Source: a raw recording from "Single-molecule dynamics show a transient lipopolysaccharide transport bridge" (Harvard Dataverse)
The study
The authors label one subunit of the machine at a time (LptA, B, C, D or E) in bacteria, inferred to be live Escherichia coli, and film single molecules by TIRF, which lights only the side of each cell next to the coverslip. By general knowledge, these proteins carry LPS from the inner to the outer membrane.

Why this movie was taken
It is one of several recordings of labelled LptB, the cytoplasmic ATPase of the inner-membrane complex, in cells with an arabinose-inducible LptC-LptA fusion; uninduced controls exist. The file name indicates induction; concentration and dye are unknown, and the labelled subunit is inferred from strain numbers. Yellow to white: LptB. Blue: cell bodies from one inverted phase-contrast still taken about 17 s earlier, repeated in every frame and possibly offset, so it cannot show change. 150 frames, 0.10 s apart, 0 to 15.2 s of a 41 s recording. Spot-rich 30.7 µm crop, 0.080 µm per pixel, smoothed, background subtracted, fixed contrast; the brightest objects saturate. No stimulus is recorded during the movie, and there is no bleach or drift correction. Spots can vanish by bleaching, blinking or leaving the lit zone; some may be dye on the glass.

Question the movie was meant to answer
How do LptB molecules behave when the LptC-LptA fusion is induced, compared with uninduced cells?

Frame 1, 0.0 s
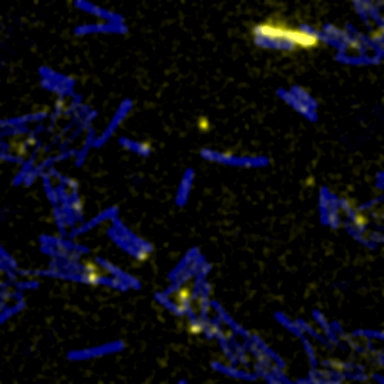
Each of these rods, inferred to be E. coli, must ship LPS to its outer membrane, where it forms a barrier against detergents and many antibiotics. In work elsewhere, an LptB dimer on the cytoplasmic face of the inner membrane burns ATP to drive LptF and LptG, which pull LPS out of that membrane and push it through LptC and a periplasmic bridge of LptA to LptD-LptE. A complex joined to such a bridge should be nearly stationary, because it is anchored at the outer membrane; an unbridged one should wander in the inner membrane, and free LptB should move faster still. Inducing the LptC-LptA fusion could therefore change how long LptB stays put, though one condition alone cannot show it.

At the start, detectable LptB is sparse: a few compact spots lie on or beside cells, several in the crowded groups, while many rods show none. Fast molecules would blur into background, so such rods need not lack LptB. One rod glows along its whole length, far above the rest, probably from excess label, perhaps in a damaged cell. An isolated spot away from any cell outline is probably dye on glass. Mobility cannot yet be judged.

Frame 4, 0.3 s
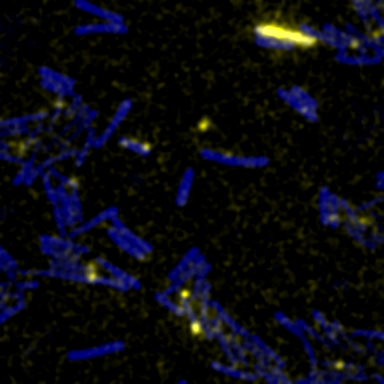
Some LptB already looks held in place. Two compact spots in the lower central cell group stay within about 0.1 µm over 0.3 s, as does the spot at one end of a short, separate rod. Inner-membrane proteins studied elsewhere mostly diffuse at about 0.05-0.4 µm²/s (PMC4276291), and even 0.1 µm²/s would carry them roughly 0.35 µm in this time, so these molecules are probably in slow or anchored complexes. A bridge to the outer membrane would explain that, but so would dye stuck to the glass: the isolated off-cell spot is just as still, so stillness alone does not prove a bridge.

Other signals are brief. A spot at one rod's end fades sharply between 0.1 and 0.2 s without visibly travelling, and a faint off-cell spot is gone by 0.3 s. The off-cell loss is probably bleaching or blinking; the cell-associated one could also be LptB starting to move too fast to detect. Three intervals cannot separate these.

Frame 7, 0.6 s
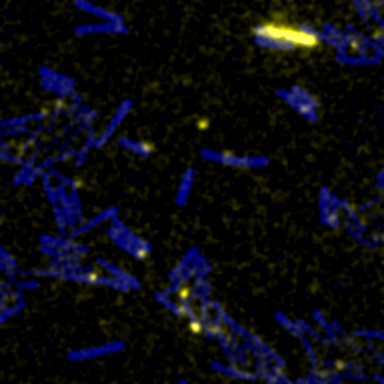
The held LptB stays held while other molecules leave or enter the detectable state. The two compact spots in the lower central group have now kept their places for 0.6 s, in which free wandering at 0.1 µm²/s would typically cover about 0.5 µm. That strengthens the case for slow or anchored complexes, but the off-cell spot remains just as fixed.

Around them LptB turns over quickly. In the group left of these spots, a two-lobed signal becomes one compact spot by 0.4 s, so probably one of two neighbouring molecules bleached, blinked or moved off. A spot in the cell group at the far right fades over several frames and is lost by 0.5 s. The end of the short rod away from its held spot lights up at 0.3-0.4 s and is dark again by 0.5-0.6 s. Conversely, the signal at the end of one paired rod, weak since 0.2 s, recovers between 0.4 and 0.6 s within about 0.2 µm of where it lay at 0 s. A dye recovering from a blink in an already slow complex explains that more simply than a new LptB arriving, though replacement is possible.

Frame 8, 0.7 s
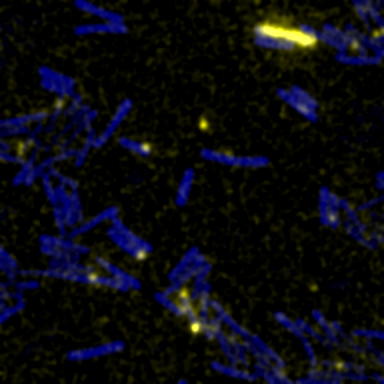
LptB mostly stays where it was over this 0.1 s, and the main change is within the lower central group. The upper of its two held spots dims without moving, while the lower one stays bright. A weaker LptB signal, present about 1.2 µm from the upper spot since 0 s, now lies in a broader haze among the rods between them. The haze could be one or more mobile LptB molecules smeared during the exposure, as expected for complexes without a bridge or for LptB off the membrane. It could also be out-of-focus light or noise, whereas the weak signal inside it behaves like another slow molecule. Dimming of the upper spot in place fits dye flicker better than release, which should end in loss or displacement.

The LptB at the end of the paired rod persists within about 0.15 µm, still close to its place at 0 s, so a slow complex with a flickering dye fits better than a fresh capture. A weak spot beside the left-hand cells fades, without a visible track.

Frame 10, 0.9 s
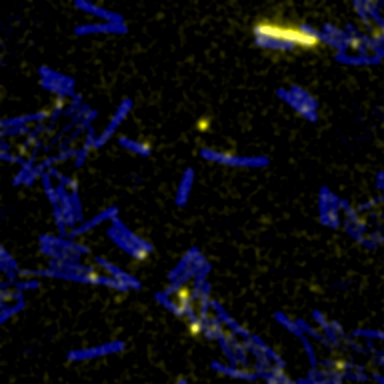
A dim, slow LptB in the lower central group flickers rather than moves. The weak signal about 1.2 µm from the upper held spot, detectable in the same place since 0 s, brightens by roughly a third at 0.8 s and falls back by 0.9 s while shifting no more than about 0.2 µm. Haze is drawn out from it toward the upper spot at 0.9 s, so a mobile LptB passing through could add to the signal, but the compact part did not have to arrive from elsewhere. The overlapping rods hide which cell it belongs to.

The upper held spot is bright again in its old place, which supports dye flicker over release. The LptB at the end of the short rod dims without visibly travelling, so flicker or a shift out of the lit zone is likelier there than escape along the cell. The paired-rod LptB stays put, still consistent with a slow complex.

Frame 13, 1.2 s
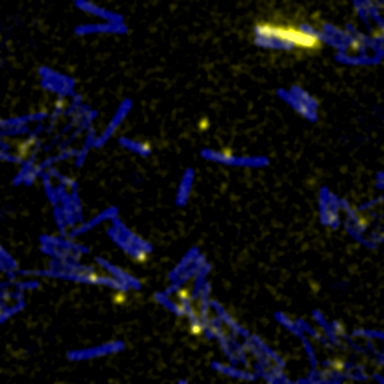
The longest-held LptB molecules now look more firmly anchored, because their dips in brightness reverse with little or no change of position. The paired-rod signal nearly fades at 1.0 s and returns by 1.2 s within about 0.2 µm, and the short-rod LptB also recovers in place. The isolated off-cell spot dims just as abruptly, so dye flicker explains these dips better than LptB unbinding and rebinding. In the lower central group, the weak signal near the upper held spot keeps its place at its usual brightness, as a dim, slow molecule would.

LptB signals also strengthen on the curved rod and in the far-right group where each was already faintly present, which could be slowing, capture or dye recovery. Beside the lower left rods, a faint patch becomes a bright spot at 1.2 s. It lies roughly 0.5 µm outside the cell outline, so it could be LptB in a displaced cell or dye on glass. Another off-cell signal lasts only one frame.

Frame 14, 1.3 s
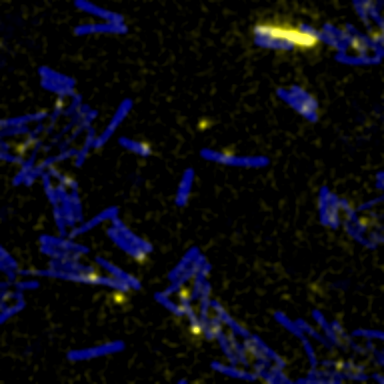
Little changes for LptB over this 0.1 s, and most detectable molecules stay in slow or immobile states. The two held spots in the lower central group keep their places. The bright spot beside the lower left rods survives a second frame within about 0.1 µm, so it is not a one-frame flash, but its place outside the outline still leaves dye on glass possible.

LptB on the curved rod dims in place, as does the signal at the end of the paired rod. Both look more like flicker than escape, and the curved-rod gain at 1.2 s now gives weaker support for capture.

In the small cluster below the brightly filled cell, one weak LptB spot stays within about 0.1 µm while a fainter neighbouring signal spreads into haze. That could be a second, mobile LptB beside a slower one, perhaps an unbridged complex, but the change is close to noise and the touching rods may not share it.

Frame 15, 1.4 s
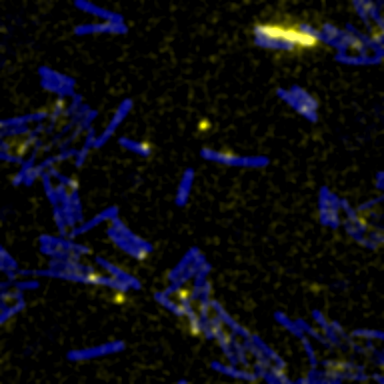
Most detectable LptB is still held in place over this 0.1 s, and the changes are mainly in brightness. In the lower central group the lower held spot now dims sharply within about 0.1 µm of its old position, while the upper one stays bright. Weak signal also extends from the dimmed spot toward the upper one, which could be a second, mobile LptB or the start of a release. The isolated off-cell spot brightens about as abruptly, so flicker remains the simpler reading unless the dimmed spot fails to recover.

One LptB signal may have moved. Near the top of the rods just below the crowded left-hand group, a weak spot is replaced by another about 0.5 µm away. Diffusion at 0.1 µm²/s would typically cover only 0.2 µm in this time, so this is either an unusually fast step, perhaps by an unbridged molecule, or two molecules blinking in turn.

In the small cluster below the brightly filled cell, the weak LptB spot stays put.

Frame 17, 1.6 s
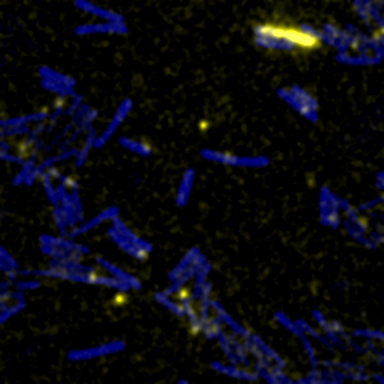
Anchored LptB still dominates, but the lower held spot in the lower central group has not recovered: it stays dim in place through 1.5 and 1.6 s. A lasting partial drop weakens the case for brief flicker. Because LptB works as a dimer, loss of one of two labels from a complex that remains anchored would fit, though focus or a slow recovery could too. Full release looks unlikely while signal remains there. Beside it, two weak signals at 1.5 s give way to one broader patch, either mobile LptB or unrelated molecules blinking.

Near the top of the rods below the crowded left-hand group, the displaced LptB holds at 1.5 s, then by 1.6 s is about 0.4 µm back, close to where the signal lay at 1.3 s. One unbridged complex shuttling over about half a micrometre would do this, but so would two held molecules blinking in turn at the two places; a second weak signal nearby confuses the identity further. In the packed rods at the far right, LptB gathers into a faint spot near one end, possibly slowing or a dye switching on.

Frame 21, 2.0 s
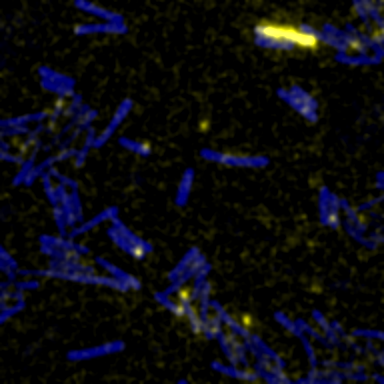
LptB anchoring now ends mostly by losing signal in place, with little sign of release along the membrane. A spot on the lower left rods holds through 1.9 s and is gone at 2.0 s with no detectable track, as expected for bleaching, although LptB dissociating into fast cytoplasmic motion would look the same. The bright spot outside those rods also fades in place at 1.9 s and then disappears, ending about 0.8 s of stillness that dye on glass could equally explain. In the lower central group, the dimmed lower spot has almost merged into haze, consistent with losing a remaining label.

LptB at the end of the paired rod brightens and shifts about 0.2 µm early on, then stays put: slow, confined motion, so capture remains plausible. The LptB atop the rods below the crowded left-hand group moves about 0.4 µm at 1.8 s and a further 0.2 µm by 1.9 s before it is lost at 2.0 s. These graded steps are easier to explain by a mobile, perhaps unbridged, molecule than by two fixed sites blinking.

A compact spot appears abruptly beside the lower central rods, perhaps LptB arriving or dye switching on.

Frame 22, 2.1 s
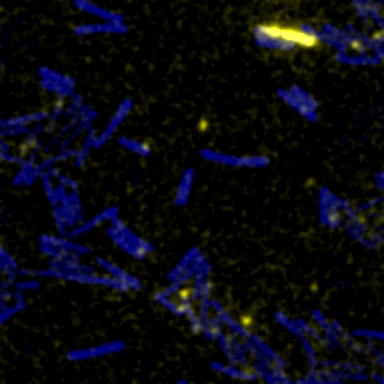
Slow or anchored LptB still dominates over this 0.1 s, but the curved rod loses a molecule it has held since the start. Its weak signal near mid-cell, in one place through 2.0 s, drops out at 2.1 s. A fainter, broader glow lies about 1.5 µm along the same cell, but that glow was already there at 2.0 s while the mid-cell spot was still lit. The held molecule therefore need not have produced it: bleaching, blinking or fast release would all end the mid-cell signal, and the glow could be a separate mobile LptB or noise.

Elsewhere, LptB at the end of the paired rod dims without moving, as it did before recovering by 1.2 s, so flicker is likelier than escape. The upper held spot in the lower central group is unchanged, and a weaker neighbour stays within about 0.3 µm. The new spot beside the lower central rods persists in place for a second frame, so it is no one-frame flash, but its position off the outline still allows dye on glass.

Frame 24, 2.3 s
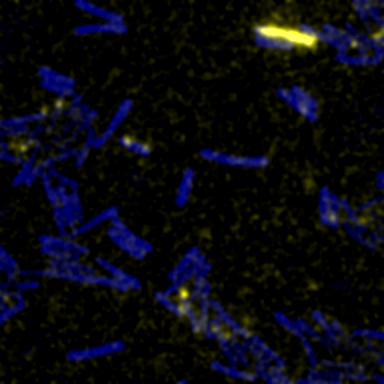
The short separate rod again carries two LptB signals. A second spot emerges at 2.2 s at the opposite end, about 1.6 µm from the original, and brightens there by 2.3 s; the same end was lit briefly at 0.3-0.4 s. Because both are visible together, the first molecule did not simply cross the cell. The returning signal could be one slow LptB whose dye switches on and off, or a different molecule slowing at a membrane complex; no track leads to it.

LptB at the end of the paired rod has gone by 2.2 s and stays undetected. It recovered from a similar dip near 1.0 s, so a blink remains possible, as do bleaching and release. The isolated off-cell spot, still since the start, and the spot beside the lower central rods also dim in place and vanish. The off-cell loss shows that dye loss alone can end a long-lived signal, so disappearance cannot be counted as unbinding.

The upper held LptB in the lower central group remains fixed.

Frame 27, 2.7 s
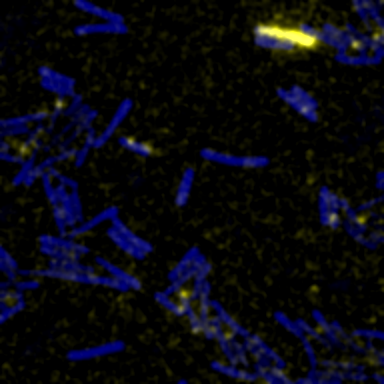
Slow or anchored LptB persists, and the second signal on the short separate rod lasts. It stays near its end through 2.7 s while drifting about 0.25 µm inward along the cell, and the first molecule keeps the opposite end. About half a second of residence fits LptB held in a slow membrane complex better than fast passing diffusion, but a dye that switched on in an already slow complex would look identical. On the paired rod, the LptB lost by 2.2 s returns weakly at 2.4-2.6 s in its old place and is dark again at 2.7 s, so its earlier loss was probably a blink.

The lower central rods show how blinking can imitate movement. Two weak LptB signals about 1 µm apart are both visible at 2.3 s; the one farther from the held spots fades at 2.4 s and reappears at 2.7 s in its old place while the other persists. A jump therefore counts as movement only where intermediate positions are seen.

In the far-right group, LptB brightens at a site it has occupied since about 1.0 s, as flicker would. The upper held LptB dims without moving, as it has before.

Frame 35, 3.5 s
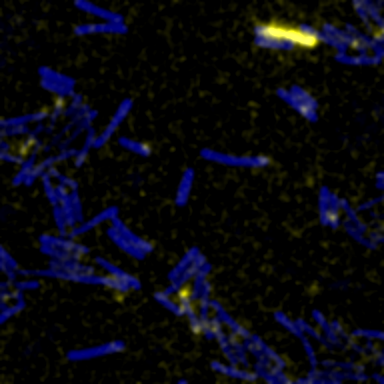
LptB anchoring now looks durable at a few sites. The upper held molecule in the lower central group brightens around 3.2 s without leaving its place. It has stayed there for 3.5 s, in which free diffusion at 0.1 µm²/s would typically cover over 1 µm. A bridged complex would behave this way, but stuck dye remains possible.

Lower in that group, LptB brightens again by 2.8 s within about 0.2 µm of the lower held spot that had dimmed from 1.4 s. That molecule may therefore have flickered and stayed, though a second one at the same place is possible. It trades brightness with a site about 1.4 µm away: one dominates at 2.8 s, the other at 3.1-3.2 s, and both are visible at 3.5 s. Two slow molecules flickering fit better than one hopping.

On the short rod, LptB persists at the end facing the curved rod, while the opposite signal fades, recovers by 3.4 s and is undetected at 3.5 s, so release cannot be inferred. In the far-right group, the LptB that had held its site since about 1.0 s is lost at 2.8 s without a track. A signal appears at one end of the curved rod at 3.5 s, too new to interpret.

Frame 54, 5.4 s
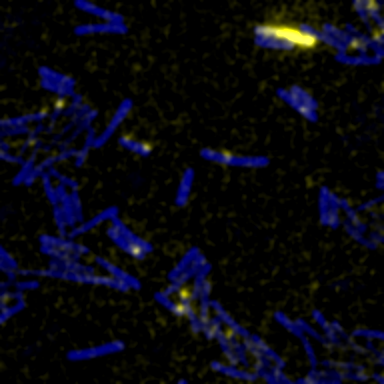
LptB returns to a site on the curved rod that it had held before. The signal seen at one end at 3.5 s is gone by 3.8 s. A spot then reappears about 3 µm away along the cell from 4.2 s, in the same place as the signal lost at 2.1 s, and stays there to 5.4 s. With no path between the two sites, a held LptB whose dye recovered, or a new molecule captured by the same complex, fits better than travel from the cell end. Over a second of renewed residence suits a slow, perhaps bridged, complex.

LptB on the short rod regains its missing end signal by 3.7 s and occupies both ends again, which supports flicker over release at 3.5 s. The upper held molecule in the lower central group keeps its place, and the dim companion about 1.2 µm away, there since 0 s, brightens by more than half from 5.1 s. On the paired rods LptB appears at 5.1 s about 0.5 µm from its last position and shifts about 0.3 µm by 5.4 s, so slow mobility or a second molecule is possible. In the separate cluster toward the far right, a spot held since the start fades in place and is lost by 4.8 s, as bleaching or release could cause.

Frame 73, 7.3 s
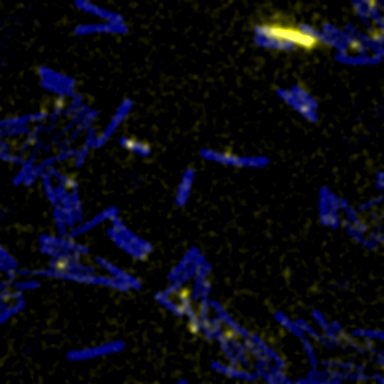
LptB on the paired rod now looks slowly mobile rather than fixed. Its signal disappears at about 6.0 s and returns brightly at 6.3 s. From 6.7 to 7.3 s it can be followed frame by frame about 0.5 µm toward the cell end as it dims. Membrane diffusion at about 0.1 µm²/s would cover that, so an unbridged complex is possible. The gap at 6.0 s could hide a change of molecule, but it comes before this movement.

Most other LptB stays anchored. The upper held molecule keeps its place through 7.3 s, and the curved-rod molecule holds its site at steady brightness, now for about 3 s since its return. On the short rod the end away from the curved rod goes dark at 6.2-6.6 s and lights up brightly at 6.7 and 7.1-7.3 s, while the other end stays occupied throughout. Farther down the lower central group, LptB flares at 6.0 s, nearly vanishes at 6.3 s and recovers close to its old place, which favours flicker over unbinding and rebinding.

The upper molecule's companion weakens, while LptB strengthens by 7.0 s about 2 µm away, again where the lower held spot first lay. LptB also appears on the lower left rods by 6.7 s and persists to 7.3 s, by capture or dye recovery.

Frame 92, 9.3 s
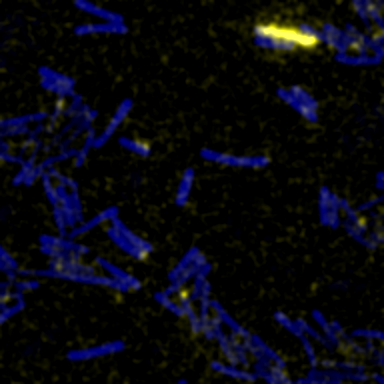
LptB gives its clearest movement so far atop the rods below the crowded left-hand group. A spot there appears at 8.6 s, steps about 0.6 µm between 8.7 and 8.9 s, and stays near its new place until 9.2 s before it is lost. Because it is seen in every frame, one mobile, perhaps unbridged, LptB that then slows fits better than two molecules blinking in turn.

Elsewhere LptB is mostly held or lost in place. The upper held LptB in the lower central group keeps its place for 9.3 s. Its companion fades by about 8.4 s, and the LptB farther down, bright at 7.7 s, is gone by 8.4 s, so bleaching or fast release could explain either. On the curved rod, LptB dims in place from about 8 s, brightens at 9.1-9.2 s and dips sharply at 9.3 s, which resembles flicker more than release.

LptB at the end of the paired rod is clear again from 8.3 s and wanders within about 0.5 µm, with a dark frame at 9.0 s, so it is confined rather than fixed. The short rod keeps LptB at the end facing the curved rod while the opposite signal disappears. On the lower left rods LptB dims, recovers at 9.0 s and dims again in place, as flicker would. LptB is also back in the far-right group by 9.1 s, at the place lit during the first seconds.

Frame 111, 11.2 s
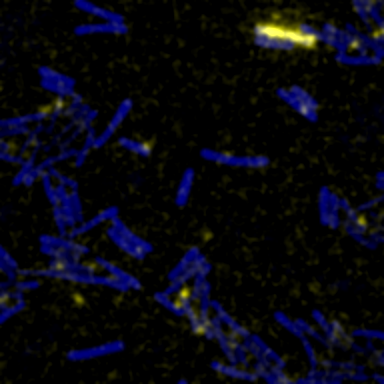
LptB keeps returning to the same sites, so signal losses by 9.3 s overstated the loss of anchored molecules. On the curved rod the signal is back at its long-held site by 9.5 s, at its usual brightness, and persists to 11.2 s; that fits a blink better than release. On the short rod the end lost by 9.3 s is bright again from 10.3 to 10.8 s and then fades, while the other end stays occupied. In the far-right group LptB also recovers in place after gaps.

The upper held LptB in the lower central group endures to 11.2 s, and its companion reappears close to its former place from about 10.7 s. About 2.6 µm away, near the site of the original lower held spot, LptB flares at 10.7-10.9 s, then dims and shifts roughly 0.5 µm, so some slow mobility is possible. LptB on the paired rod vanishes at about 10.0-10.6 s and returns weaker, leaving blinking, movement or replacement open.

Outside the lower left rods, the off-outline spot lost at 2.0 s is lit again until about 10.4 s in the same place. If it is dye on glass, recurrence alone does not prove that a site exchanges LptB. Fresh off-cell spots at 11.2 s likewise show that sudden appearance alone does not prove capture.

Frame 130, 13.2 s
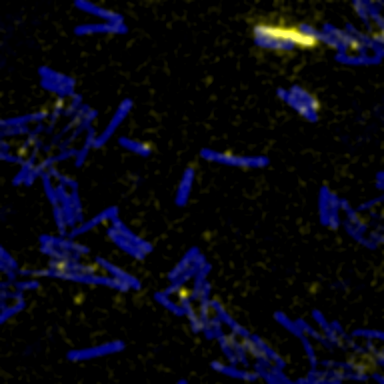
The short separate rod adds to the evidence that some LptB moves within a membrane. While one molecule stays at the end facing the curved rod, a second bright signal appears beside it at 11.8 s, is lost for a frame at 12.0 s, and then shifts further along the cell, about 0.65 µm from its start by 12.3 s. A separate lobe at the far end joins it at 12.4 s. The moving signal then hovers within about 0.3 µm until 12.9 s and is undetected by 13.2 s. About 0.65 µm in half a second is within reach of an unbridged complex diffusing at 0.1-0.4 µm²/s, and hovering suggests confinement; dyes blinking in turn remain possible across the gap.

Elsewhere anchoring persists. The upper held LptB in the lower central group reaches 13.2 s, though its close companion is lost by about 11.8 s. The curved-rod LptB brightens and dims at its old site. On the cluster below the brightly filled cell, an edge signal appears at 11.8 s, fades and returns close to its place, as flicker would. LptB in the far-right group fades without a track. An off-cell spot equally fixed throughout shows that stuck dye can still mimic anchoring.

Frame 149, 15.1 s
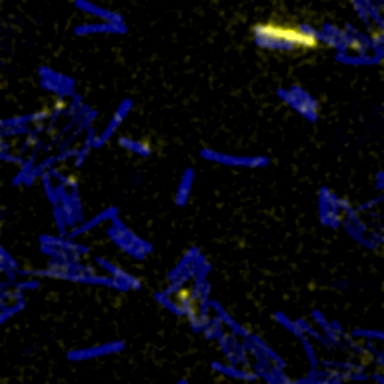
The short separate rod shows LptB moving within a cell while other molecules stay held. At 13.5 s a bright signal peaks near mid-cell, and by 13.6 s the end away from the curved rod is lit too. The bright peak drifts about 0.3 µm toward the end facing the curved rod by 13.8 s and about 0.3 µm more by 14.1 s, beside the steady molecule there. Membrane diffusion could produce this, as expected of an unbridged complex. The bright spot at 14.5 s could be that molecule overlapping the held one, or dyes blinking together. By 15.1 s only the held molecule's usual signal remains.

The upper held LptB in the lower central group lasts to 15.1 s, and its companion flashes compactly at 13.7-13.8 and 14.6-14.7 s, as a flickering molecule would, amid diffuse signal that may be mobile LptB. Atop the rods below the crowded left-hand group LptB appears by 14.1 s, moves about 0.5 µm by 14.6 s and then slows. The curved-rod LptB is lost by 13.6 s, and that on the lower left rods holds until 14.4 s and is gone at 14.5 s; release and bleaching are inseparable in both. Slow and mobile LptB probably coexist, but only uninduced cells can show whether the fusion shifts that balance.

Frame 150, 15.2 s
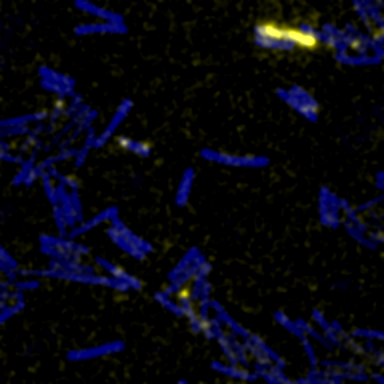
LptB ends this stretch much as it began, with a few anchored molecules and others flickering in and out of detection. On the short separate rod, the end away from the curved rod lights up within 0.1 s, while the LptB at the other end, about 1.8 µm away, remains visible. The resident molecule therefore did not cross the cell. Because this end has lit up repeatedly, a held LptB whose dye recovers is a simple explanation, which tempers my case for movement here at 13.5-14.5 s; a mobile molecule slowing there remains possible.

The upper held LptB in the lower central group is unchanged at 15.2 s. About 3 µm away, diffuse signal gives way to a compact spot, perhaps LptB slowing or another dye switching on. The LptB atop the rods below the crowded left-hand group dims sharply in place, so its capture remains unproven. An off-cell spot also vanishes, so sudden loss again need not mean unbinding.

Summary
LptB is the cytoplasmic ATPase that, in work elsewhere, drives LPS out of the inner membrane and along a periplasmic bridge to the outer membrane (PMC9972910). A bridged complex should be nearly stationary; an unbridged one should wander.

Most detectable LptB here was held in place and flickered. The steadiest signal, in the lower central group, kept its position from 0 to 15.2 s, although it lies in a gap between the earlier-imaged outlines, so stuck dye remains possible. The curved-rod site was lit from 0 to 2.0 s, dark for 2 s, and occupied again from 4.2 to 13.5 s with brief dips. The short rod kept a signal at one end throughout, while its other end lit up repeatedly, first at 0.3-0.4 s and last at 15.2 s. A minority moved: about 0.5 µm on the paired rod at 6.7-7.3 s, about 0.6 µm atop the rods below the crowded left-hand group at 8.7-8.9 s, and on the short rod at 12.1-12.3 and 13.5-14.1 s. Many signals vanished without a track, so release and bleaching could not be separated.

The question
This movie alone answers the question only partly. Under induction most trackable LptB looks slow or anchored, and a minority moves within the membrane. Faster LptB would blur into background, so the immobile share is probably overestimated. Off-cell spots were just as still, and the one lost at 2.3 s shows that loss need not mean unbinding.

Other recordings of the dataset give a direction. Among isolated spots followed for at least 0.5 s, apparent diffusion exceeded 0.05 µm²/s in 10-20% of tracks in four induced recordings (17% here) and in 28-29% in two uninduced ones; counting only brighter spots gave 2-14% against 21-24%. That is what one would expect if the fusion holds more LptB in place. It is only a hint: there are two uninduced fields, all crops are spot-rich, off-cell dye was not removed, and labelling and strain labels differ between recordings. Dwell times were not corrected for bleaching, so whether the fusion lengthens LptB's stay is not answered.

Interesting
1. LptB signal recurs at the same curved-rod site (0-2.0 s, then 4.2-13.5 s), with no measurable offset. This could be one blinking molecule or a lasting complex that different LptB molecules visit. Confidence in recurrence is high, in exchange low: an off-outline spot also went dark at 2.0 s and was lit again in place at 9.2-10.4 s. Two-colour sparse labelling and blinking measured in fixed cells would separate them.

2. LptB signal repeatedly occupies both ends of the short rod (for example at 0.4, 2.2-2.7, 7.1-7.5, 10.3-10.8 and 15.2 s). Poles may retain transport complexes, or curved membrane may simply concentrate the projected signal. Confidence in a polar preference is low, with one clear cell. Mapping many cells, with a freely diffusing membrane protein as control, would test it.

3. A few sites never went dark in 15.2 s, including the upper held spot, the steady short-rod end and a spot in the small cluster below the brightly filled cell, while many others lasted only a second or two. They may be complexes or clusters carrying several labels, or stuck dye, since one faint off-cell spot was equally constant. Confidence in two kinds of site is moderate, in their nature low. Step-counting to full bleaching and unlabelled-strain controls would help.

